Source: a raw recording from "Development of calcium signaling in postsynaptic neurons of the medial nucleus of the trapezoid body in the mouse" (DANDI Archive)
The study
The authors image calcium in neurons of the medial nucleus of the trapezoid body (MNTB), an auditory brainstem relay whose neurons are each driven by a giant glutamatergic synapse, the calyx of Held. Brainstem slices come from mice aged one day to three weeks, spanning hearing onset at about day 12, and receive transmitter receptor agonists or trains of electrical stimuli.

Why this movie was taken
It is one of many recordings in the collection, made to compare ages and stimuli, and was not chosen for what it shows. Female mouse, postnatal day 21, electrical stimulation at 100 Hz; stimulus times are not stored. Widefield fluorescence of GCaMP, brighter when calcium rises. Left: fluorescence, fixed contrast, not corrected for bleaching. Right: dF/F against each pixel's running 40 s median after removing a linear trend, smoothed, from -1.9% (black) to +5.6% (white), dark grey being no change; slow or sustained changes may be lost. On the right, paired light and dark edges suggest tissue movement, and horizontal bands or uniform shifts may be optical. No motion correction. One raw frame in 3 is shown, about 3 s apart, from 0 to 312.7 s; pixels binned 4x4. Scale not recorded; orientation may be rotated or mirrored.

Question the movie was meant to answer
Does calcium in MNTB neurons change during 100 Hz electrical stimulation at this age, and if so, where and when?

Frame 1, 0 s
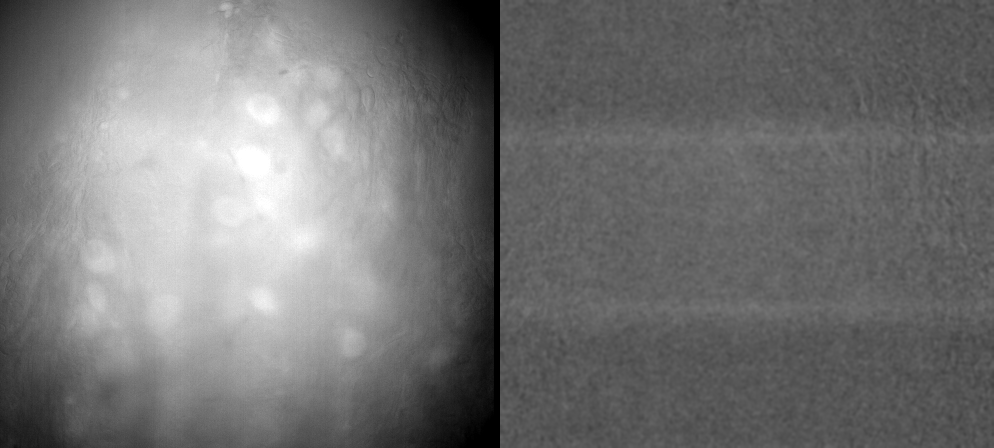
The principal neurons of the MNTB are at a steady calcium level here, with no cell-shaped response: dF/F is flat apart from horizontal bands that are probably optical. About a dozen rounded, GCaMP-bearing somata stand out from a hazy background of out-of-focus cells and neuropil, and the fibrous texture along the flanks is probably myelinated axon bundles.

From other work, each of these neurons receives one calyx of Held from a globular bushy cell in the opposite cochlear nucleus. The calyx's glutamate opens AMPA receptors and drives a precisely timed spike, and the neuron in turn sends glycinergic inhibition to neighbouring auditory nuclei. Spikes admit calcium through voltage-gated channels, while glutamate receptors and internal stores can add more. By day 21, well after hearing onset, synaptic currents are brief, NMDA receptors sparse and calcium buffering and clearance strong, so 100 Hz is a modest rate that may leave only a small somatic rise. The train tests this.

The uppermost bright soma has a dimmer centre, consistent with GCaMP excluded from the nucleus. Its neighbour saturates the display; high expression, raised resting calcium or slicing damage could each explain that, so baseline brightness does not reveal activity.

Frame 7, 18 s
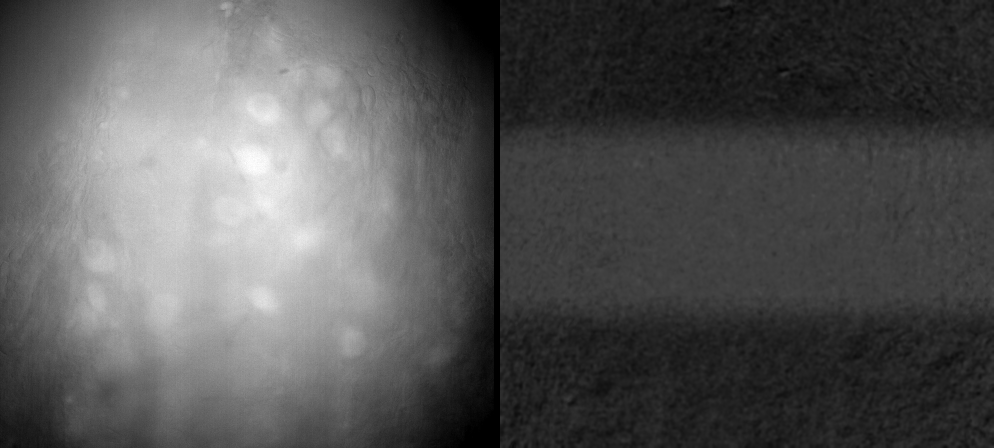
The MNTB neurons still show no detectable calcium response: through 18 s no soma, neither the saturated cell nor its dimmer neighbours, separates from its surroundings in dF/F. The strongest change, at about 15 s, brightens both outer bands while the middle darkens, and it has reversed by 18 s. Its straight edges run across somata, neuropil and fibre tracts alike, so it is almost certainly optical; calcium entering through synapses or spikes would follow cell outlines.

Somata and background haze dim together in the raw fluorescence, which fits GCaMP bleaching or weakening illumination better than many cells lowering their calcium at once. Fine paired streaks along one fibrous flank around 6 to 12 s suggest the axon bundles shifted slightly, not that they fired.

Either the train has not begun, or these mature neurons are clearing what enters, or their input axons were not recruited. With stimulus times missing, the silence cannot yet distinguish these, and the bands could hide a small rise.

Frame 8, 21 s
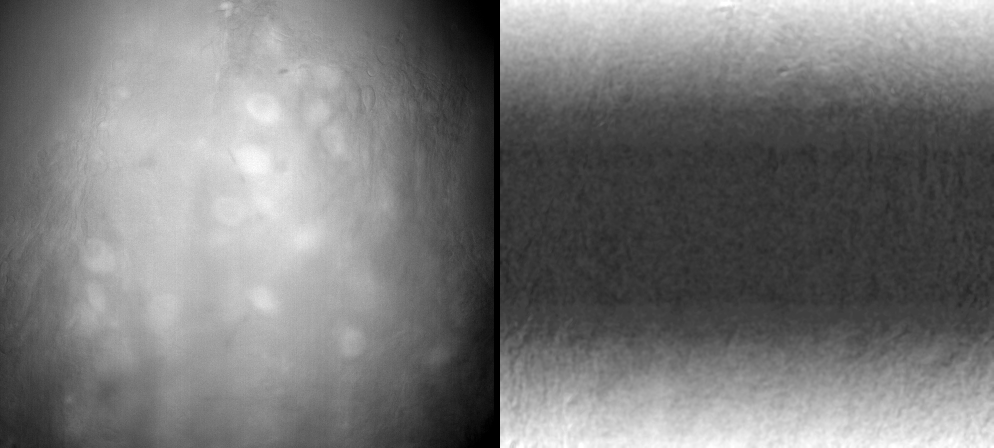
The MNTB neurons still show no calcium response at 21 s. The outer bands of the field brighten by up to about 5% in dF/F while the middle dims slightly, but somata, haze and fibre bundles all change together. A synaptic or spike-driven rise would instead stand out as individual cell bodies, each driven by its own calyx. The bands are mirror-symmetric and have flipped sign since 18 s, so the cause is probably uneven illumination or exposure across the camera rows.

The cells are not equally informative here. Several somata lie in the flat middle, including the brightest one, which has now dimmed to just below the display limit, and none of them rises above its surroundings. That argues against a large calcium load in them at this moment. Cells near the upper and lower edges sit under the brightening, where a rise of a few percent could be missed by eye. Whether the train has started remains unknown.

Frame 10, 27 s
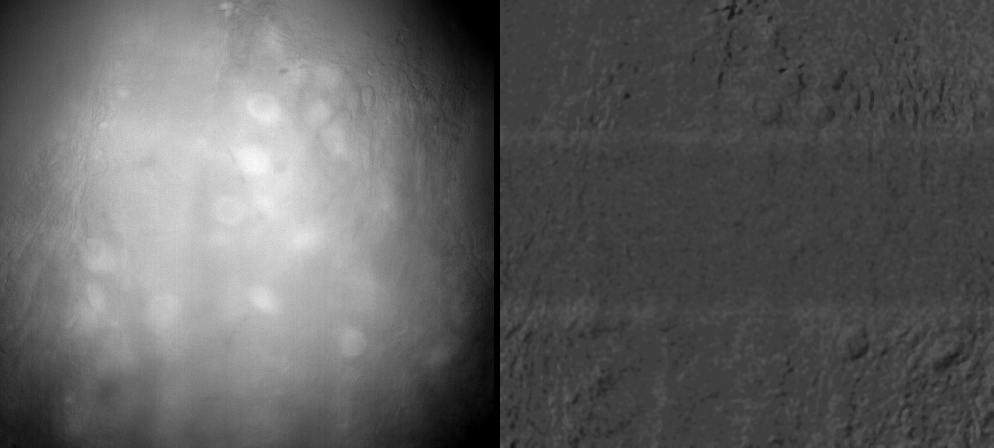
The MNTB neurons still show no calcium rise at 27 s, and this is a better test of the outer cells than the last frames. The banding persisted through 24 s and has now collapsed to two thin lines, leaving most of the field near zero dF/F. Somata near the upper and lower edges, previously hidden under the brightening, can now be judged, and none brightens as a whole cell.

A few of these somata do appear in dF/F as rounded outlines, two low on one flank and fainter ones among the upper group. They are shaded like a relief, with light and dark edges and no bright interior, and nearby axon bundles and tissue creases show the same pattern. The slice has therefore probably shifted or changed focus slightly, a change already hinted at by 24 s. Calcium entry should fill the cytoplasm with signal instead. Any rise is below detection here, or the train has yet to start.

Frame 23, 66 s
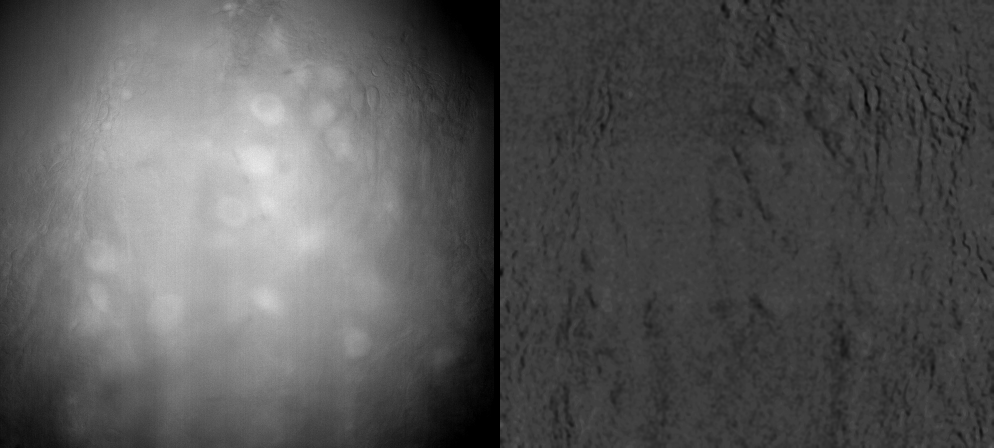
The MNTB neurons still show no calcium response by 66 s, and this interval includes the cleanest test so far. The bands return at 33 s, are nearly gone by 39 s, and leave dF/F almost flat at 48 to 54 s. No soma then brightens as a filled cell body, so any rise in those frames was below detection. A brief transient could still fall between the displayed frames, which are 3 s apart.

The slice itself is drifting slowly. By 66 s the somata have moved together in one direction by a small fraction of a cell diameter. Dark edges therefore appear along the trailing sides of somata and beside the axon bundles, where they should not be read as calcium falling. The cause is probably the tissue settling or the bath flow.

Somata and haze also continue to dim together, consistent with GCaMP bleaching. Neither drift nor dimming shows whether the train has begun.

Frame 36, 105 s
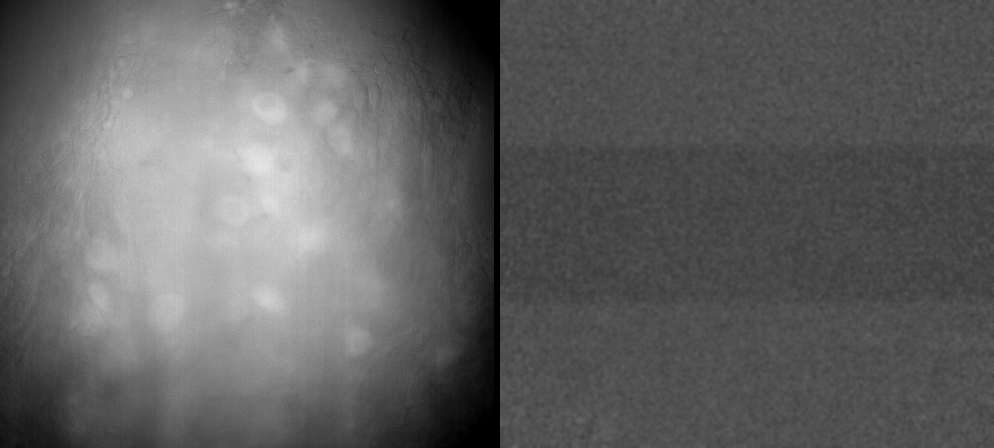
The MNTB tissue brightens abruptly and everywhere at once, and moves as it does so, but no soma shows a calcium rise of its own. Between 72 and 75 s the raw fluorescence steps up by about 3 to 4%; dF/F shows only part of this because its running baseline absorbs the rest. The step is nearly the same in bright centre, dim margins, somata, haze and fibre bundles, and the somata gain no more than their surroundings (within about 0.3%). It fades only slowly and has not returned to the earlier trend by 105 s. A calcium rise should be strongest where GCaMP-bearing cells and active inputs are, and should clear within seconds, so a change in illumination or exposure is more likely, though a very diffuse neuropil component cannot be excluded.

From 72 to 81 s the slice also slips back against its slow drift, by about 5 to 8% of a soma diameter, outlining cell bodies, fibre bundles and a thin, straight process with light and dark edges. It returns by about 87 to 90 s and then drifts on in its original direction. The partly filled look of one upper and one lower soma is explained by this movement.

The abrupt onset makes this a candidate stimulus time; evoked swelling can change slice optics (PMC3585794), but a bath, lamp or stage disturbance is equally possible.

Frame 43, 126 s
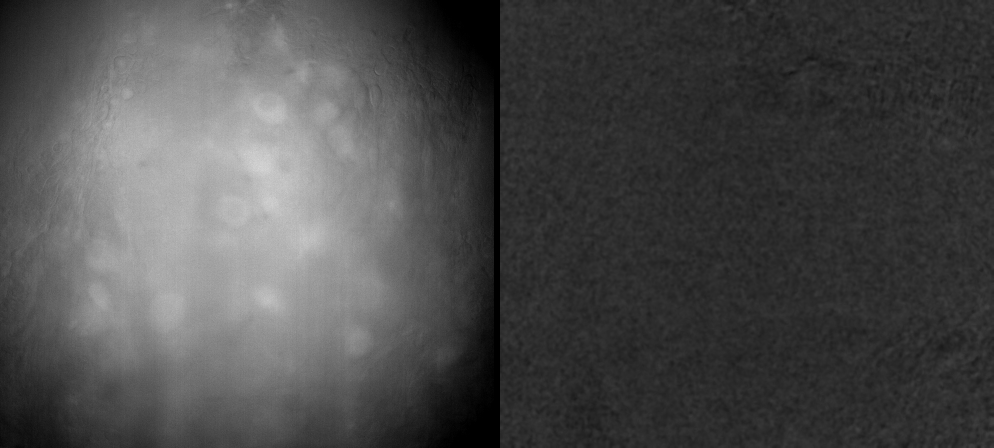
The MNTB neurons still show no calcium response between 105 and 126 s. The field is nearly flat at 108 and 120 s, and no soma then stands out as a filled cell body, including the two that looked partly filled during the earlier disturbance. Their failure to brighten again is consistent with motion having caused that appearance. A small dark patch near the lower edge at 108 to 111 s matches no visible soma and is probably something passing over the slice, not a cell losing calcium.

At 126 s somata, haze and fibre bundles all fall together by roughly 0.7%. A drop this even and abrupt points to illumination or a slight focus change rather than synchronized calcium clearance. Faint relief in the axon bundles and tissue creases of one flank suggests that the slice is also moving slightly again. Whether this begins a second disturbance like that at 72 to 78 s, or has anything to do with the train, cannot yet be told.

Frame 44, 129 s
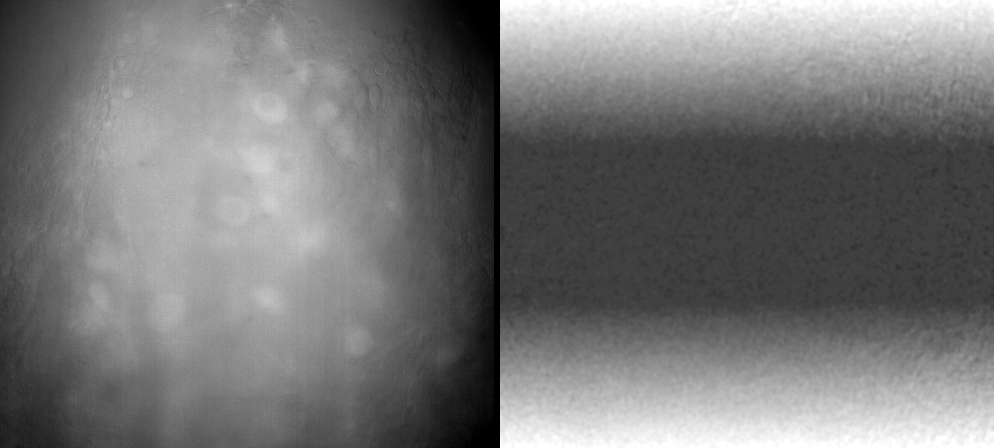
The MNTB neurons still show no calcium rise at 129 s. The somata in the middle of the nucleus, including the brightest cell, sit at zero dF/F with no filled cell bodies among them. The roughly 0.7% fall at 126 s has gone from dF/F there within about 3 s, but the raw fluorescence regains less than half of what it lost, so part of the fall is a lasting step absorbed by the baseline. Cells and neuropil share it equally, which supports an optical cause over synchronized calcium clearance.

Toward the upper and lower edges, somata, haze and fibre bundles all brighten together by up to 5% or more. This is the earlier straight-edged banding again, not recruitment of calyx inputs, and it could hide a small rise in the outer cells.

The axon bundles along one flank keep their faint relief, so the slice probably remains slightly displaced. It has not grown into a disturbance like that at 72 to 81 s. Nothing here shows whether the train is running: the central cells may be unstimulated, or their calcium load may be too small or brief to detect.

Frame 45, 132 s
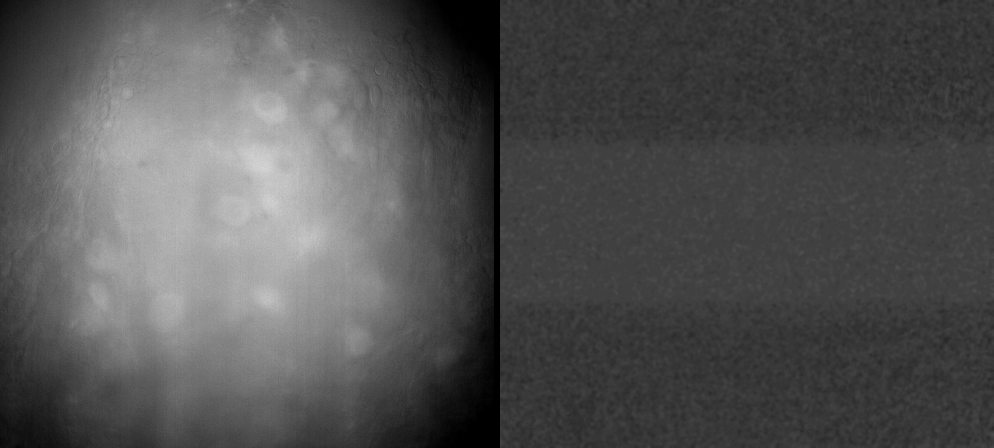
The MNTB neurons still show no calcium response at 132 s, and the outer cells can be judged again. The brightening that covered the somata near the upper and lower edges has gone within about 3 s, leaving those regions only a few tenths of a percent below zero and the middle of the nucleus close to zero. No soma in either region, including the brightest cell, remains as a filled cell body.

If the brightening at 129 s had hidden a large, lasting calcium load in the outer neurons, some cell-shaped signal should probably have outlived it, since GCaMP typically takes from a few tenths of a second to seconds to decay. None did, although a small or brief rise could have ended between frames. The axon bundles along one flank show only faint residual relief, so the slice is nearly still, and the displacement suspected at 126 s has not developed further.

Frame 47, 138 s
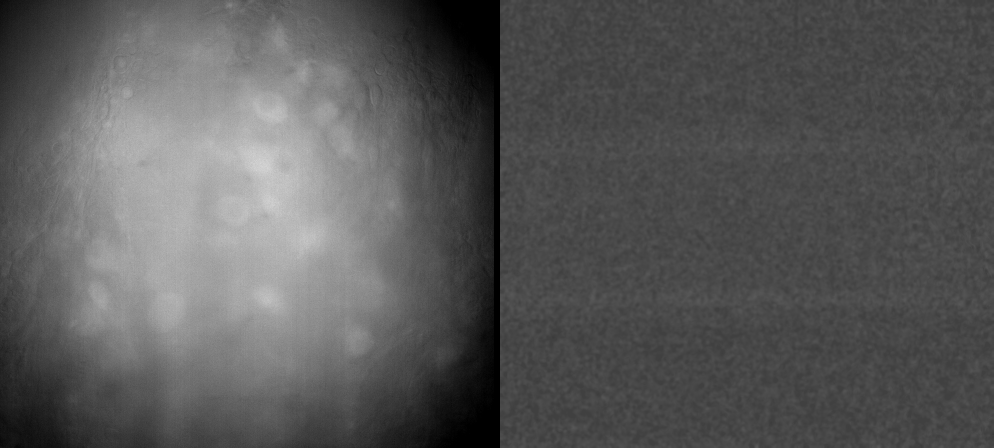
The MNTB neurons still show no calcium response between 132 and 138 s, and this is among the most even tests so far across the whole nucleus. The outer cells' small deficit fades by 135 s. By 138 s somata, haze and fibre bundles sit together only about 0.2% above zero, apart from two faint optical lines. No soma separates from its neuropil as a filled cell body, in the middle or near the edges. A rise shared so evenly by cells and fibres is better explained by illumination than by calcium entry.

The axon bundles lose their last relief by 138 s, although the tissue still creeps slowly, by well under 1% of a soma diameter per frame, too slowly to draw edges against the running baseline. Motion is therefore unlikely to be masking a sizeable response here. If the train is running now, any sustained somatic load is below detection, perhaps because mature neurons buffer and clear calcium well. Unrecruited axons or a train not being delivered would look the same.

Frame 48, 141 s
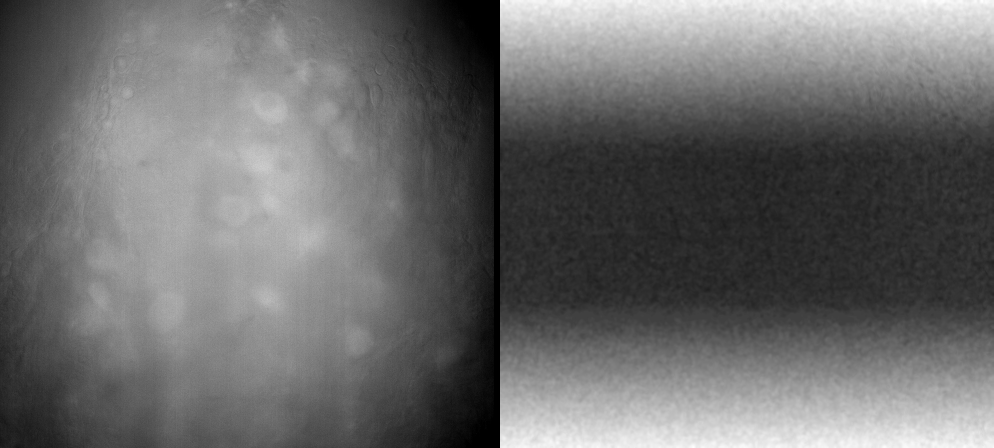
The MNTB neurons still show no calcium response at 141 s. Somata, neuropil and fibre bundles in the middle of the nucleus fall together to about 0.7% below baseline, while tissue toward the upper and lower edges rises together by up to about 5%. Neither change follows cell outlines, so this is the recurring optical banding, not inhibition of central neurons alongside excitation of outer ones.

The central neurons remain testable because the dimming is so even: a soma loading with calcium should still stand out against its neuropil, and none does. This includes the brightest cell, which is well below the display limit. The outer somata are again under a steep brightening that could hide a rise of a few percent.

Faint streaks reappear in the axon bundles of one flank as the slow drift of the slice continues. Whether the train is running remains unknown.

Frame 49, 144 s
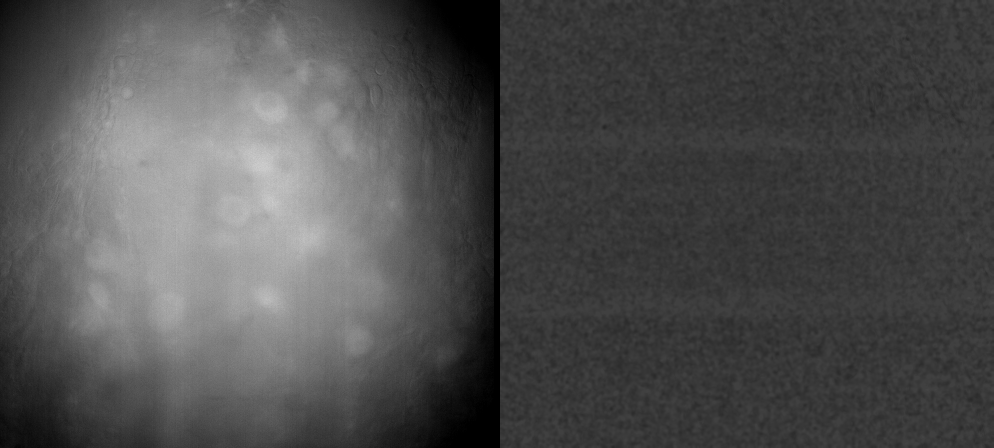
The MNTB neurons still show no calcium response at 144 s, and the outer cells can be judged again. The brightening over them has gone within 3 s, leaving somata, neuropil and fibre bundles within a few tenths of a percent of zero. No filled cell body remains in either region. As at 132 s, a large, lasting calcium load in the outer neurons would probably have outlived the banding, though a small or brief one could have been missed.

The central deficit shrinks in dF/F, but the raw fluorescence regains only about a quarter of its 1% fall. The tissue has therefore dimmed in a lasting step shared by cells and haze, as a lamp or exposure change would produce; neurons lowering their calcium in unison would be a poorer explanation. The brightest soma is far from clipped, and its flat dF/F counts as evidence against a sizeable rise.

The axon bundles along one flank keep faint relief, consistent with slight residual movement. Effective buffering, unrecruited axons or no train all remain possible.

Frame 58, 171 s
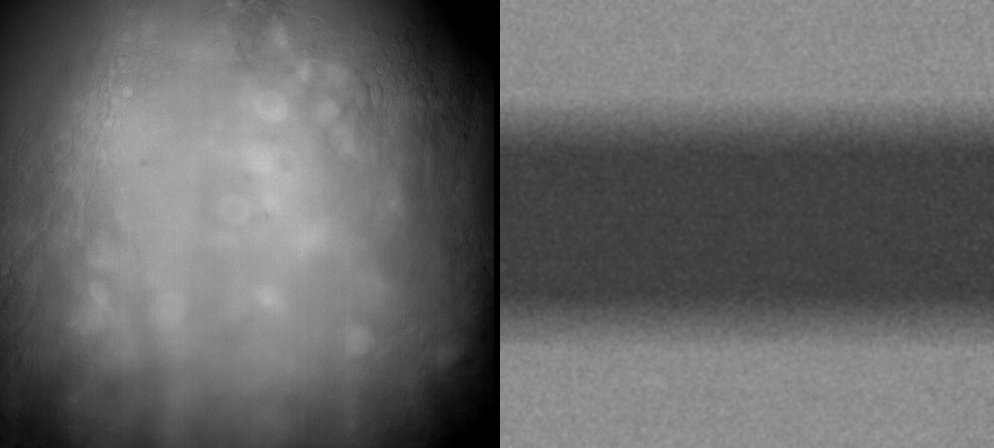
The MNTB neurons still show no calcium response between 144 and 171 s. At 162 and 168 s the nucleus is nearly uniform, with cells, neuropil and fibre bundles within about 0.2% of zero, and no soma stands out as a filled cell body in the middle or near the edges. A sustained calcium load was therefore below detection then, although a brief one could have fallen between displayed frames.

The outer tissue dips by roughly 0.7% at 150 s, rises slightly at 153 and 165 s, and is about 2% up at 171 s while the middle stays at zero. These reversals cross cells and fibres alike, so they remain optical, and at 171 s they again limit what the outer somata can reveal.

Fine relief in the axon bundles of one flank is clearest at 153 to 156 s and almost gone by 162 s. The whole nucleus creeps during this interval, with a small step of about 2% of a soma diameter near 162 s that does not reverse, so fading relief does not mean the tissue has returned. The movement is far weaker than that at 72 to 81 s and gives no evidence that the train began.

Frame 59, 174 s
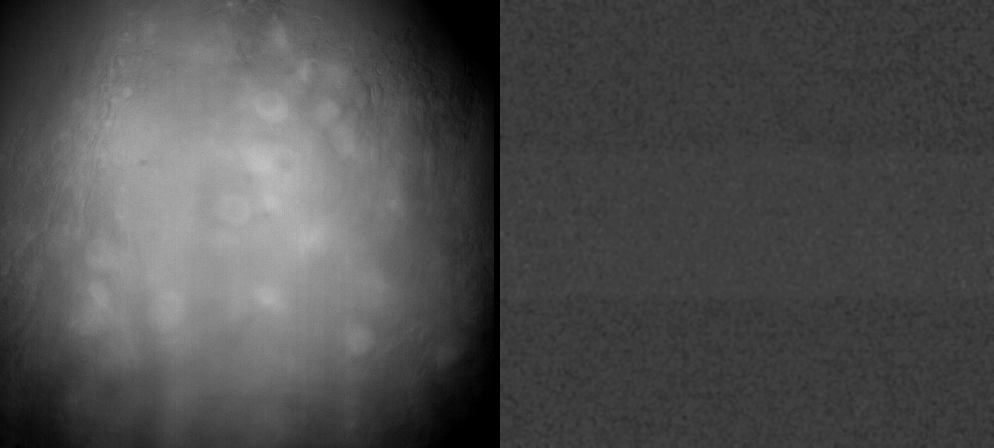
The MNTB neurons still show no calcium response at 174 s, and the outer somata can be judged again. The roughly 2% brightening over them at 171 s has vanished within 3 s, leaving cells, neuropil and fibre bundles there only about 0.1 to 0.2% below the middle of the nucleus, which stays at zero. No filled cell body remains in either region. The loss was equally fast and complete in somata and fibre tracts, as expected if illumination or exposure changed, whereas neurons clearing calcium would probably differ from cell to cell.

The axon bundles show no clear relief, so the slice is nearly still and motion is unlikely to be hiding a sizeable response. A sustained somatic load is therefore below detection at this moment, but a small or brief rise in the outer cells at 171 s cannot be excluded. Whether the train was running remains unknown.

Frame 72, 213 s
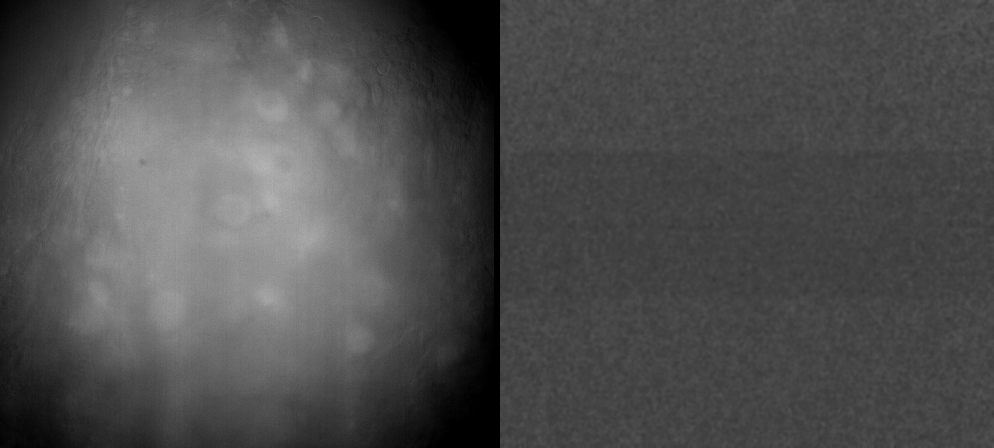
The MNTB neurons still show no convincing calcium response between 174 and 213 s. Cells, neuropil and fibre bundles are evenly near zero dF/F at 180 s, fall together by about 0.3 to 0.5% at 183 to 189 s, and show outer brightening of roughly 1.3% at 192 and 207 s, all optical in pattern.

At 201 s the whole field is about 0.2% up, and one upper soma and two lower ones look slightly brighter still, by about 0.2% at most and mainly along one side of each cell. The soma means rise less than 0.1% above their surroundings, and the axon bundles show relief at the same moment, just as the slow drift of the slice reverses. Movement is therefore more likely than calcium filling the cytoplasm.

By 213 s this signal has gone and the outer tissue is only about 0.2% above the middle, with no filled cell body in either region. Any sustained load is therefore below detection, and the gradual raw dimming still fits bleaching. Nothing here reveals when the train ran.

